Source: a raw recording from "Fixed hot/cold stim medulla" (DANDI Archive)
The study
The authors image live larval zebrafish by two-photon microscopy while the water flowing past them is warmed and cooled, and ask how neurons of the medulla represent hot and cold stimuli.

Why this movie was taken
It is one of many; hindbrain planes were recorded one after another, each during its own run of the same temperature sequence. This is plane index 12 of fish 95 (6 days post fertilisation, nac -/-; Elavl3-H2B:GCaMP6s), aimed at the medulla; neighbouring regions may be included. Nobody chose it for its content. One grey panel shows H2B:GCaMP6s in neuronal nuclei; each small spot is a nucleus, brighter when its neuron is active. The 171 frames are 6.3 s averages covering 0-1068 s, so faster events are blurred. Pixels are 0.893 µm (field about 400 µm). Smoothed 1.3 px, fixed contrast, no motion or bleaching correction; fine speckle is photon noise, the focal plane can drift, and the picture may be rotated or mirrored. Approximate temperatures: 24.7 °C at start; 19.0 at 80 s; 24.9 at 107 s; 30.1 at 161 s; 33.7 at 224 s; 31.0 at 327 s; about 19 at 419-501 s; about 25 at 544-630 s; about 32 at 664-734 s; 24.3 at 871 s; about 18.5 at 926-972 s; about 28 at 1010-1022 s; 25.3 at 1052 s; 28.9 at end.

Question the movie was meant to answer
Does nuclear calcium signal in this plane change with water temperature, and if so where and when?

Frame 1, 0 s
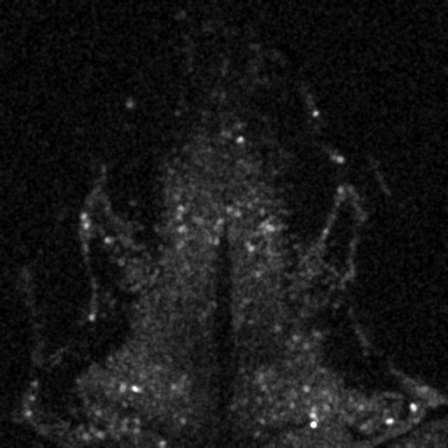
Neurons of the larval hindbrain lie here on both sides of a dark midline gap, probably ventricle or cell-poor midline tissue. The neural tissue tapers toward one end, probably the spinal side, and broadens toward the other, probably the rostral hindbrain. Thin outlines beside the brain may be ear or other head tissue.

In larval zebrafish, sensory neurons of the trigeminal and other ganglia detect temperature in the skin and excite hindbrain circuits. Other work has found hindbrain cells that follow warming, cooling, absolute temperature or the swimming these evoke. H2B:GCaMP6s reports firing as a calcium rise inside the nucleus, lagging the spikes and fading over seconds. The coming cooling, warming and holds will test whether neurons respond to change or to level, and whether responses repeat.

At 24.7 °C, most nuclei are dim. Scattered brighter ones sit in paired groups flanking the front of the midline gap and across the broad end, with roughly similar placement on the two sides. These neurons may be spontaneously active, but one frame cannot separate activity from stronger sensor expression, so their brightness says nothing yet about temperature. This is the baseline to compare with the first cooling, to about 19 °C by 80 s.

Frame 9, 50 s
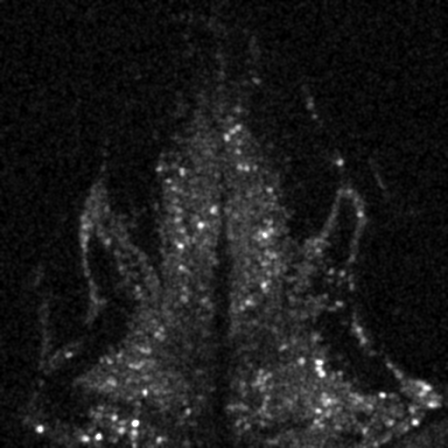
Neurons begin to be recruited as the water cools from 24.7 to about 22.5 °C, most clearly in a small lateral group of the broad, probably rostral, end. Two or three touching nuclei on one side are dim until about 31 s, begin to brighten by 38-44 s and are among the brightest by 50 s, while a single nucleus on the opposite side also lights up between 44 and 50 s. Recruitment is wider than these cells: across both columns and the broad end, bright nuclei rise from about 34 at 31 s to about 52 at 50 s. The outlines beside the brain hardly change over that time, so a calcium rise is likelier than refocusing. Cooling may drive these cells, but spontaneous firing or a swim-related burst would look the same until it repeats.

The first 20 s or so are different. The midline gap lengthens and the outlines beside the brain change together, meaning the focal plane moved. Many nuclei in the columns flanking the midline came into view then and stay bright, so they need not be cold-responsive. The 0 s frame is therefore a poor cell-by-cell baseline; 25-31 s, just before cooling starts, serves better.

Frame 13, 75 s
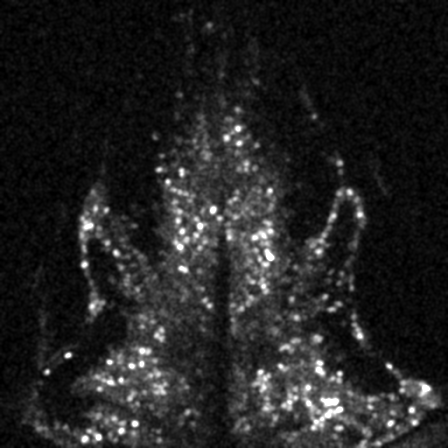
Neurons on both sides of the hindbrain become strongly active as the water nears 19 °C, and this is the best evidence so far for a cooling response. Beside the two or three lateral nuclei that lit up by 50 s and stay bright, a nearby cluster brightens from 57 s and keeps climbing. A touching pair in one midline column is dim at 63 s and among the brightest by 69 s. Across the plane, bright nuclei double from about 52 at 50 s to about 103 at 75 s, and the tissue signal reaches roughly twice its level before cooling. Such staggered onsets suit cells recruited at different temperatures or rates of cooling, although swim-related drive could also contribute. The single nucleus on the opposite side is lost by 63 s, so it was probably a brief burst or left the plane.

Refocusing contributes little to the rise at 69-75 s: the outlines beside the brain double in brightness too, yet largely keep their pattern from one frame to the next. Those outlines may include sensor-bearing ganglion cells. A general effect of cold on the sensor cannot explain all of it, since the dimmest tissue gains about 40% while the brightest nuclei gain more than twofold. Rewarming toward 25 °C at 107 s will test which cells fall.

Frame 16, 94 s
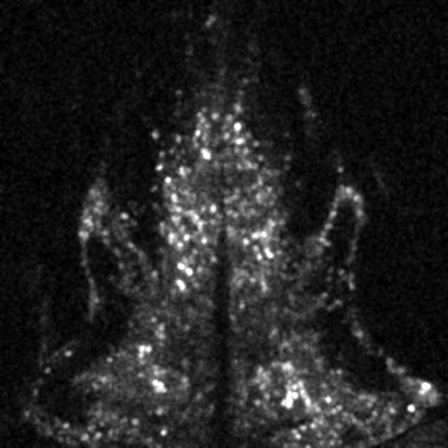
The tissue is still moving through focus as the water passes its coldest point and starts to rewarm, so most of the turnover among bright neurons cannot be read as thermal coding. Nuclei toward the spinal end come into view on both sides, while many lateral nuclei and the structures beside the brain blur or fade together by 94 s.

The lateral cluster that brightened during cooling is strong at 82 s, weaker at 88 s and nearly lost by 94 s. Loss of cold drive would do this, but so would the cells leaving the plane, so the rewarming test is compromised.

More medially in the broad end, a compact group lights up on one side from 82 s, and a roughly matching group opposite it strengthens by 88-94 s. In one midline column, nuclei also appear at 88 s and brighten by 94 s. These could be neurons driven by warming, delayed cold responders or simply newly focused cells; the next warming to 30 °C should help separate these.

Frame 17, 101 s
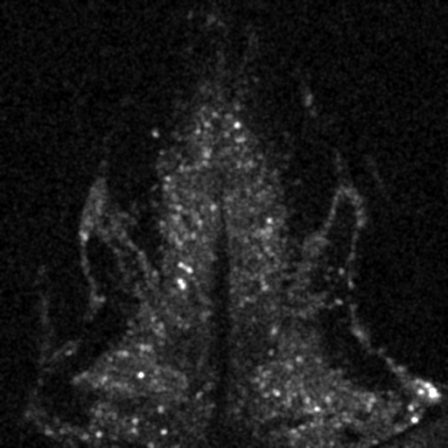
Neurons across the hindbrain lose most of their cold-period signal as the water warms towards 25 °C, through withdrawal of cold drive and a focal shift acting together. Nuclei fade on both sides, from the spinal end to the broad end, and tissue that shone at about twice its level before cooling falls back to within about 5-35% of it. Nuclear GCaMP6s usually clears over seconds, so a 6 s step can hold much of such a decay. The midline gap also extends further spinalward and the tissue beside the brain changes texture, so some of these cells have simply left the plane, and the two effects cannot be separated cell by cell.

The medial groups in the broad end, which I raised as possible warming responders, are almost lost on both sides while warming continues. That weakens the case for a sustained warming response, but a brief one remains possible. A touching pair and its close neighbour in one midline column, probably the nuclei that appeared at 88 s, stay bright through the general dimming. They are now the better candidates for warming or persistent activity. A single nucleus lights up in the broad end on the same side, but one frame cannot separate firing from refocusing.

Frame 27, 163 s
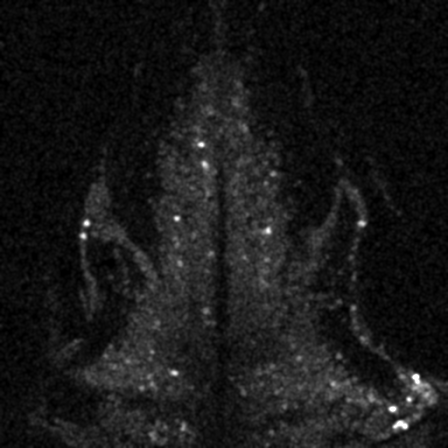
A compact group of neurons in one midline column is active while the water lingers at 24-25 °C after the first rewarming. Several neighbouring nuclei brighten by 113 s and stay bright to 144 s despite shifts in focus, a period in which the water slips from about 25 to 24 °C and only then starts to rise. They weaken by 151 s, leaving one bright nucleus at 163 s, when the water has reached 30 °C. Activity that ends as warming sets in argues against simple tracking of heat; a lasting after-effect of rewarming, a preference for intermediate temperature or bursts linked to swimming are possible.

In the opposite column, one neuron brightens from 113 to 119 s and is lost by 132 s, while others become active late. At 163 s a lateral nucleus and one near the midline are bright where dimmer spots lay at 119 s. The tissue looks similarly focused at both times, so calcium rises are likely, perhaps at a higher temperature threshold.

The touching pair and neighbour I favoured at 101 s are largely lost by 113 s, so they no longer support sustained warming activity, though refocusing contributes. The 144 s widespread brightening includes tissue beside the brain, so it is mostly focus.

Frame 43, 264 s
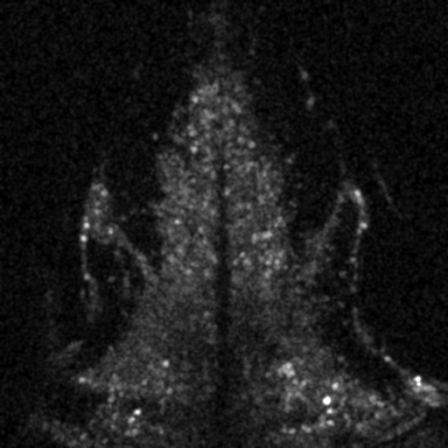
Different neurons are active at different stages of this interval, including a brief cool dip before the 33.7 °C peak, so one population does not simply track temperature. In the broad end, one nucleus bright since 163 s strengthens from 182 s, and several neighbours on its side flare together at 195-201 s, when the water has slipped from about 30.5 to 28.5 °C. The cluster is lost by 207-214 s as the water rewarms. A response to falling temperature fits, although swimming could evoke such a burst and the plane also shifts.

Across the midline, broad-end neurons brighten by 232-245 s and several stay bright at 264 s, during the hot hold. In the column on that same side, a short oblique row is faint at 195 s, bright at 214-245 s and weaker but present at 264 s. This row is the best candidate yet for a sustained heat response, but it overlaps the place of the group active at 113-144 s near 24-25 °C, so part of it may not be heat-specific.

Nuclei toward the spinal end also become sharper on both sides, so refocusing contributes to the wider brightening. The two lateral column nuclei bright at 163 s fade by 195 s and return by 220-226 s near the peak. That would suit a warm threshold, but the plane also leaves and returns over the same times.

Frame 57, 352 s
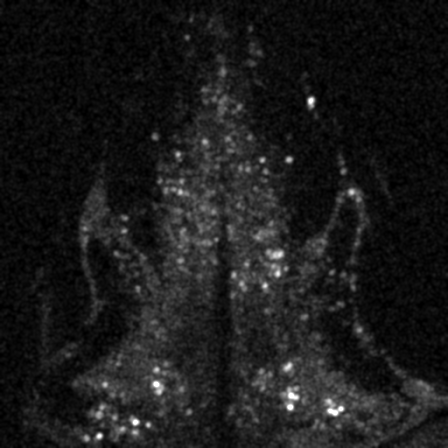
Neurons in the broad end and one midline column become more active through the late warm hold and into the next cooling, so their signal does not simply follow falling temperature. In that column, several nuclei spinal to the broad end stand out by 308 s, before the steepest cooling. A touching pair among them strengthens by 339 s and is brightest at 352 s. Near the midline in the broad end, a compact cluster also intensifies at 339-352 s, a matching medial cluster opposite rises with it, and more lateral neurons on that opposite side brighten late. This bilateral pairing suggests a common drive to both sides, though a shift of plane could uncover both. Delayed heat drive, cooling onset or swim-related activity could each contribute.

The short row I favoured for sustained heat coding persists to about 339 s and is weaker at 352 s. That fits heat drive fading as the water cools, but the plane drifts too: the midline gap shortens and spinal-end nuclei change on both sides. The cold hold will show which cells fall silent and which are cold-driven.

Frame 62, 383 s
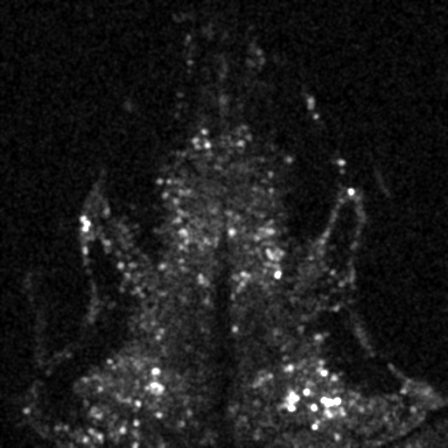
Neurons in the lateral broad end become more active on one side as the water cools rapidly, from about 28 to 24 °C. The lateral cluster is weaker at 358 s, recovers by 364 s and then grows, and several separate neighbours light up at 377-383 s. The more medial compact cluster stays bright throughout. This staggered recruitment repeats the lateral response to the first cooling: nuclei light up again in the places of the touching lateral group and of the cluster beside it. Falling temperature or a cool threshold could drive them; swim-related input remains possible.

In the midline column on that side, the touching pair dims after 352 s while its neighbour brightens by 364 s and stays bright, so adjacent neurons do not share one time course. The pair's fall as cooling proceeds argues against a sustained cold response.

The plane drifts steadily through the interval rather than in one step. The spinal end fades, and paired groups beside the midline emerge gradually from about 358 s and are clear by 371 s. Slow refocusing may bring them in and add to the broad-end rise, but the tissue beside the brain is almost unchanged between 364 and 371 s, so part of their brightening may be activity. The cold hold will test persistence.

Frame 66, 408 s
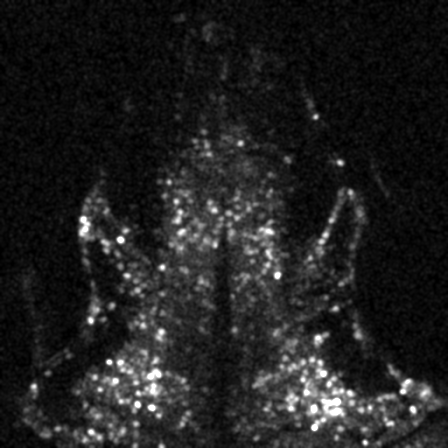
Neurons across both sides of the broad end light up as the water nears 19 °C, probably mainly by cold-driven firing. Extra nuclei appear by 396 s, and many more stand out by 402-408 s, including cells well outside the earlier lateral cluster: about 67 bright nuclei at 383 s become about 107 at 408 s, and the broad-end signal reaches more than twice its level before the first cooling. The lateral cluster stays bright while its neighbours fill in. The more medial compact cluster is only a little weaker at 408 s than at 383 s, so it joins the cool-phase activity without tracking the final steps of cooling.

Over the same frames the outlines beside the brain gain bright spots, and paired groups toward the spinal end fade, so the plane is drifting slowly and some cells are newly focused. Similar widespread brightening came with the first approach to 19 °C. Cooling may itself shift the tissue or optics, so repetition alone would not prove a cold response. Against a general effect on the sensor, the brightest nuclei gain far more than the dim tissue around them.

In the midline column, the nucleus that brightened by 364 s stays bright while the cells around it change. It remains a candidate for cool-related activity, though persistent firing or strong expression is possible.

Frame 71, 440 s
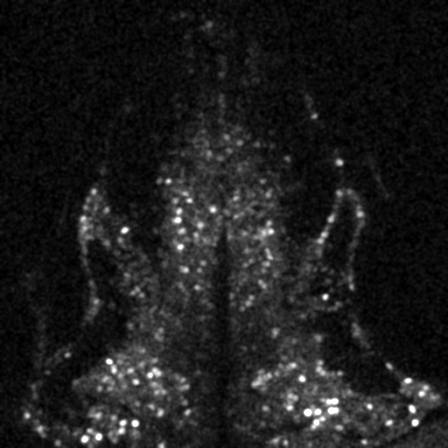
The cold response is thinning out as the water settles near 19 °C. Many broad-end neurons on both sides that lit up during the approach weaken gradually from about 421 s, while a tight lateral cluster on one side stays bright through 440 s. Bright nuclei fall from about 107 at 408 s to 80 at 440 s. This fits neurons driven by falling temperature that quieten once it levels off, beside a smaller set with sustained cold drive. A steady cold effect on the sensor would not fade like this.

The plane drifts slowly across the interval: spinal-end groups later blur and tissue beside the brain changes, so some fading is defocus. In the opposite midline column, one lateral nucleus grows from 415 to 440 s at a place that was also bright through the first cooling, which makes it a repeated cold candidate. Several nuclei at the far edge of the broad end opposite the cluster stand out from 427 s and could be delayed responders or newly focused.

In the midline column on the cluster's side, the bright nucleus, probably the one I followed from 364 s, dims by 421 s and is lost by 427 s, weakening its sustained-cold case. Just spinal to it lies a touching pair, at the place of the pair that lit up at 69 s. It is brightest at 421-427 s and fades by 440 s, suggesting a transient.

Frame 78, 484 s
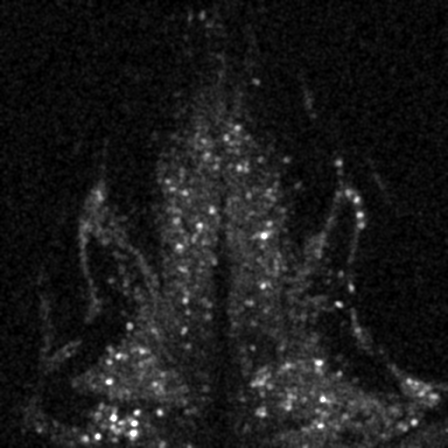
Neurons adapt further while the water stays near 19 °C, leaving a smaller set with sustained activity. Bright nuclei fall from about 80 at 440 s to 46 at 484 s. The tight lateral cluster in the broad end weakens by 452 s and is reduced to about one nucleus by 465 s. Adapting cold neurons would fade like this, but the spinal-end nuclei sharpen and the tissue beside the brain blurs over the same period, so slow drift out of focus contributes.

Other cells hold on. The lateral nucleus in the opposite column keeps most of its brightness to 484 s, and the touching nuclei nearby on the cluster's side, at the place that answered the first cooling by 50 s, stay bright too. These are now the best sustained-cold candidates because both sites have responded to two coolings. The group at the far edge of the opposite broad end grows to 484 s, so its drive builds late or it is coming into focus.

Medial clusters on both sides of the broad end brighten together at 465 s and drop back by 471 s, probably a shared burst or a brief focal shift. In the midline column on the cluster's side, one nucleus intensifies from 465 s and is among the brightest by 477-484 s, while another nearer the broad end emerges from about 452 s. A single nucleus at the opposite broad end's edge peaks at 477 s and dims by 484 s, suggesting a brief burst.

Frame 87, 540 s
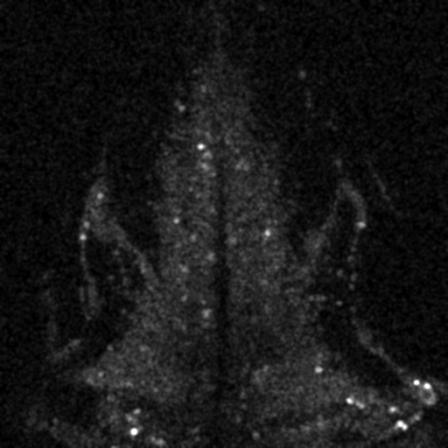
Neurons on both sides of the hindbrain lose much of their signal as the water rewarms from about 19 toward 25 °C, as expected if cold drive were withdrawn. Many nuclei still stand out at 503 s, then fade stepwise from 515 s until few remain at 540 s. The far-edge broad-end group, my cold-hold candidate, stays bright to 503 s and shrinks to essentially one strong nucleus. This timing supports cold drive and weakens stable expression as the whole explanation.

The first rewarming also brought broad dimming, but both times the midline gap extended spinalward and tissue beside the brain changed, so temperature-linked movement through focus could produce much of it. The two late-brightening column nuclei fade from about 515 s; one is lost by 528 s.

A row at that group's lateral broad-end tip lights up at 528 s and is gone by 540 s, probably a brief burst. Opposite lateral nuclei and one spinal-side column nucleus are bright at 540 s, perhaps warming-driven or newly focused.

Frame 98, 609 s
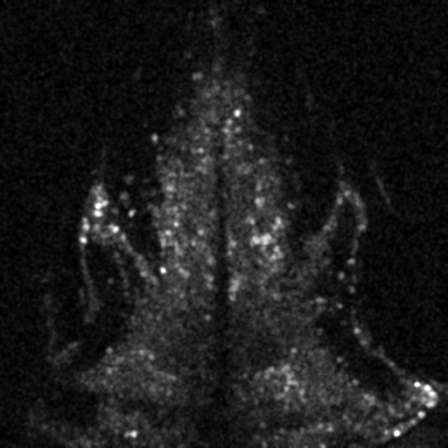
A one-sided band of hindbrain neurons becomes active as the water reaches about 25 °C, and its lateral part remains active while temperature holds nearly steady. At 547 s, a nucleus beside the midline and a more lateral cluster brighten as a short transverse row in one column, where essentially one strong nucleus stood at 540 s. The lateral part persists to 609 s as surrounding tissue changes focus, while the midline-side nucleus comes and goes with the focus and is weak by 591-603 s. The opposite column has no equally strong match, so sustained firing is more likely than refocusing alone. The lateral part lies where a group was active at 113-144 s, the earlier return to 24-25 °C. It may be a lasting after-effect of rewarming, or tonic activity unrelated to temperature, since the same place was also bright late in the cold hold.

Midline-side nuclei toward the spinal end flare at 553 s and fade by 565 s. The spinal-side column nucleus bright at 540 s disappears and returns by 578 s as the plane shifts, weakening its case as a warming responder. At 609 s many neurons brighten, including a medial broad-end cluster, but tissue beside the brain brightens too, so focus contributes.

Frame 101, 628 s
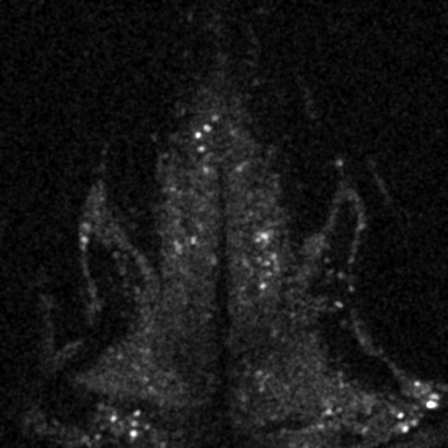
Hindbrain neurons stay active in small groups while the water is held near 25 °C, so activity here is not tied to a temperature step. The widespread signal of 609 s collapses by 616 s, together with bright cells beside the brain; this indicates that tissue moved through focus, rather than that neurons fell silent together. The medial broad-end cluster also weakens by 628 s, so its 609 s brightness is weak evidence for activity.

In the one-sided band, the compact lateral part stays bright through this shift, supporting sustained firing, but its midline-side nucleus is lost. Several neighbours just rostral to it stand out by 628 s.

Near the spinal end of the opposite column, a line of four nuclei appears at 616 s, probably by refocusing. One of them then brightens to 628 s as the tissue around it stays dim, suggesting a real calcium rise. Several far-edge broad-end nuclei on that side also emerge. If they represent heat, they should respond to the coming warming toward 32 °C.

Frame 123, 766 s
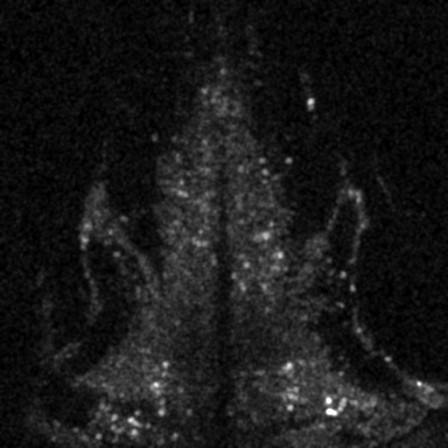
Different neurons are active as the water warms to about 32 °C and as this hold gives way to cooling, and several sites repeat those of the first hot hold. In the column opposite the one-sided band, a short streak of touching nuclei brightens by 653 s, waxes and wanes with focus, is strong at 710-716 s and fades by 741 s as the hold ends. It could be a sustained warming response, although touching nuclei at about the same place were bright in the first cold period, and both columns sharpen at 697 s through refocusing. On the band's side, the oblique row seen at 214-264 s is visible again from 697 s, which strengthens it as a heat candidate, but the tissue has also returned to a similar plane.

In the broad end on the band's side, a medial cluster builds from 697 s, and more lateral nuclei flare between 722 and 741 s and stay bright to 766 s, where nuclei were bright at 251-283 s. A rougher medial match strengthens opposite. Delayed heat drive or cooling onset fits, but the plane is drifting.

The four spinal-end nuclei are gone by 653 s, and the opposite far-edge group dims through warming, recovering later; neither supports heat coding. The band's lateral part varies but persists, so it is not tied to 25 °C.

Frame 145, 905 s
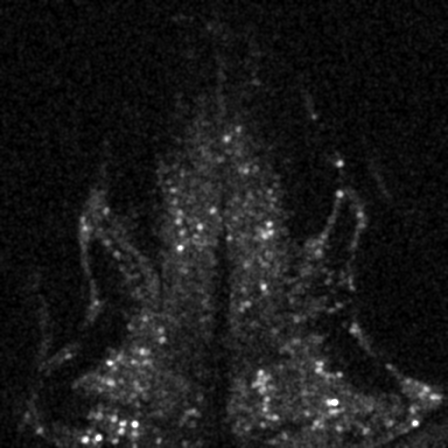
Medial broad-end neurons fire most strongly on both sides after the hot hold, then fall quiet before the water cools to about 24 °C. The cluster on the band's side and its opposite match are brightest at 779-804 s, weaker by 836 s and lost by 854-861 s. They lie where the medial clusters peaked at 339-371 s, at a similar temperature on the way down. A repeat this late in each warm cycle argues against simple heat coding and fits a transient driven by cooling. However, the outlines beside the brain show a similar plane at both times, so these cells may simply pass through focus twice; a different, more medial group emerges from 810 s as the old cluster fades.

From 886 to 905 s, as the water heads toward 18.5 °C, many lateral broad-end neurons light up on both sides after staying dim at 861-880 s, and bright nuclei rise from about 20 to 50. The outlines beside the brain change little from frame to frame here, so cold drive explains this better than refocusing, as in both earlier approaches to 19 °C. In the column opposite the band, one nucleus visible since 861 s strengthens in place, at a site bright in both earlier cold periods.

The opposite far-edge group stays bright near 24 °C, weakening its cold-specific case. The band persists too, suggesting tonic activity or strong expression.

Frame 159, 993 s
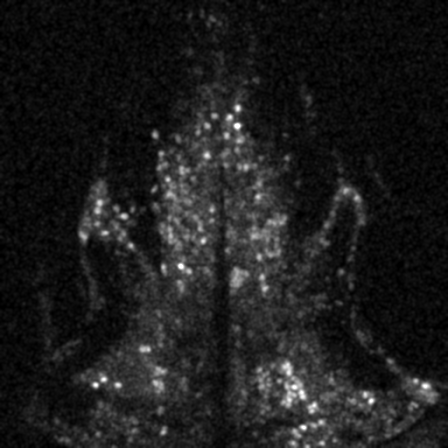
Hindbrain neurons on both sides respond to the third cooling, then quieten before rewarming is well under way. Bright nuclei number about 57 at 911 s, peak near 71 at 930 s and thin out to about 38 by 980 s, although the water sits near 18.5 °C from 926 to 972 s. The same cells are probably being driven again: about four in five of the nuclei bright at 911 s lie where a nucleus was bright at 75 s, far above the few per cent expected by chance. The overall rise is weaker than in the earlier coolings, about 1.2-1.5 times rather than twice the first baseline. The main outlines beside the brain hold their position from frame to frame, so this is strong evidence for cold drive that adapts, though slow drift still contributes.

The medial broad-end cluster, the band and the opposite far-edge group outlast many of these cells, staying visible to 980 s. Sustained cold drive, tonic firing and strong expression remain possible.

At 993 s, during rapid warming, the plane jumps: the far-edge group vanishes, nuclei crowd both columns, and cells appear beside the brain on one side. A patch wider than one nucleus appears beside the midline, perhaps a tight cell group or large cell. This turnover, including the enlarged broad-end cluster, cannot be assigned to warming.

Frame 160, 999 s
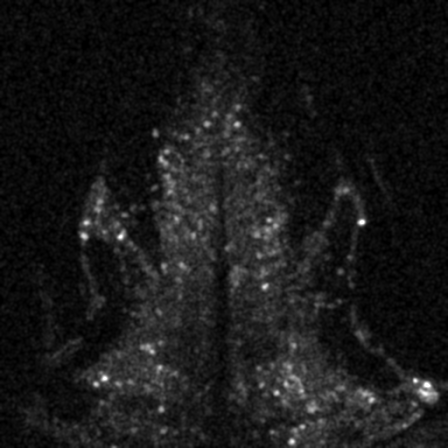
Neurons on both sides of the hindbrain lose signal together while the water is still warming fast toward 28 °C, most likely because the tissue is still moving through focus after the jump at 993 s. Nuclei that crowded both columns dim within one 6 s step, as does the patch beside the midline, which keeps its place. Nuclear GCaMP6s usually fades more slowly than this, so withdrawn cold drive alone is unlikely, although the two earlier rewarmings also brought broad dimming.

The enlarged broad-end cluster, on the same side as the patch, breaks up: its bright central nucleus is lost and a fainter ring of neighbours remains. Its 993 s enlargement was therefore brief and is not evidence of sustained warming drive.

Against the general dimming, a few nuclei at the lateral edge of the opposite column brighten, and one nucleus lateral to the patch remains bright. They are tentative warming candidates, but spots beside the brain also brighten, so refocusing could explain them.

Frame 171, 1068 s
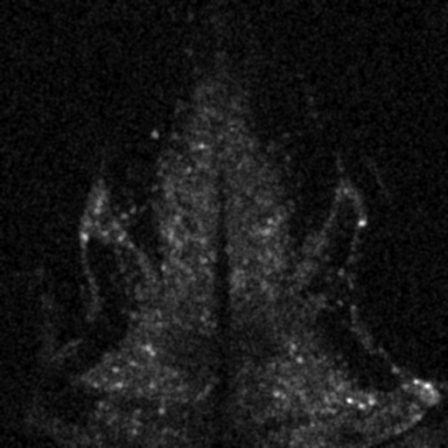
No hindbrain neurons show a warming response that lasts to the end. A streak of touching nuclei in the column opposite the patch brightens as the water holds near 28 °C, peaks at 1024 s and is gone by about 1043 s. It occupies the place of the streak active in the second hot hold, so it is a repeated warming candidate, though nuclei there were also bright in the cold. By 1068 s the tissue beside the brain, including its isolated spot, looks much as it did at 999 s, so the two times can be cautiously compared. Most lateral-column nuclei and the nucleus lateral to the patch, my tentative warming candidates, are gone at 28.9 °C, so any warming activity was brief. A compact group in the patch-side column, probably the band's lateral part, persists, again fitting tonic firing or strong expression.

Broad-end neurons on both sides brighten at 1037-1056 s as the water cools from about 28 to 25 °C. Some opposite nuclei lie about where a cluster flared at 195-201 s, during the earlier brief dip from the warm. A patch-side row is strongest at 1055 s and weaker by 1068 s, as the water rewarms. Cooling drive fits, but opposite lateral nuclei were already bright at 1011 s, and drift recurs. Midline-side nuclei in the opposite column stand out from 1030 to 1055 s, then vanish as the plane shifts.

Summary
Skin thermosensory neurons excite hindbrain circuits, and H2B:GCaMP6s reports the resulting firing as slow nuclear calcium signals. Here, neurons in both columns and the broad, probably rostral end were recruited at each approach to 19 °C. Bright nuclei rose from about 34 to 103 by 75 s, to 107 at 408 s, and from 20 to 71 by 930 s. They thinned while the water stayed cold (to 46 by 484 s, 38 by 980 s), which suggests adaptation, and nearly all dimmed on rewarming (12 at 540 s). The third response was weaker.

Warmth recruited smaller, changing sets. An oblique row in one column was visible at 214-339 s and again from 697 s, but overlaps a site active near 24-25 °C at 113-144 s and from 547 s. A streak in the other column was bright at 653-729 s and 1012-1030 s. Medial broad-end clusters on both sides peaked late in or after hot holds (339-371 s, 779-804 s), and broad-end cells flared as the water dipped briefly from warm (195-201 s, 1037-1056 s). Focal shifts that follow temperature still limit single-cell claims.

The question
Yes for cold. Nuclear calcium rises in both columns and the broad end on each cooling, and largely in the same cells: about 80% of nuclei bright at 911 s lie where nuclei were bright at 75 s, against about 3% by chance. The most useful comparisons are 31 with 75 s and 880 with 911-930 s, where the outlines beside the brain change little from frame to frame while bright nuclei triple. A uniform cold effect on the sensor is unlikely, because bright nuclei gain far more than dim tissue and the signal fades in constant cold. Another plane of this fish and another larva show the same three peaks.

Heat coding is not established. The similarly focused 163, 653-666 and 1005 s frames share several nuclei, but the plane returns with warmth, so return to focus explains them as well. The 628 s frame is differently focused and cannot test this. Swim-related activity was not measured.

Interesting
1. A compact lateral group in one column has bright nuclei within about two nuclear widths of one place in cold, neutral and warm water, so it did not first arise near 547 s. It may fire tonically or express the sensor strongly. I am fairly sure of the persistence, but not that the cells are the same. Silencing activity, or imaging a second, calcium-insensitive nuclear label, would separate these.

2. Medial broad-end neurons peaked after both hot holds at matching places on both sides. They could signal cooling onset, delayed heat drive or swimming, or pass through focus twice. Confidence is low to moderate. Varying hold length and cooling rate while recording tail motor output would test this.

3. The tissue plane seems to follow temperature and its history: the midline gap is shorter at 440 s than in the warmer 163 and 1068 s frames, and cooling after the second hold retraces the planes of the first. The 0 s frame shares the short gap of 440 s but not its plane, so these two should not be compared cell by cell. Confidence is moderate to high; volumetric imaging with a static label, with and without paralysis, would test it.

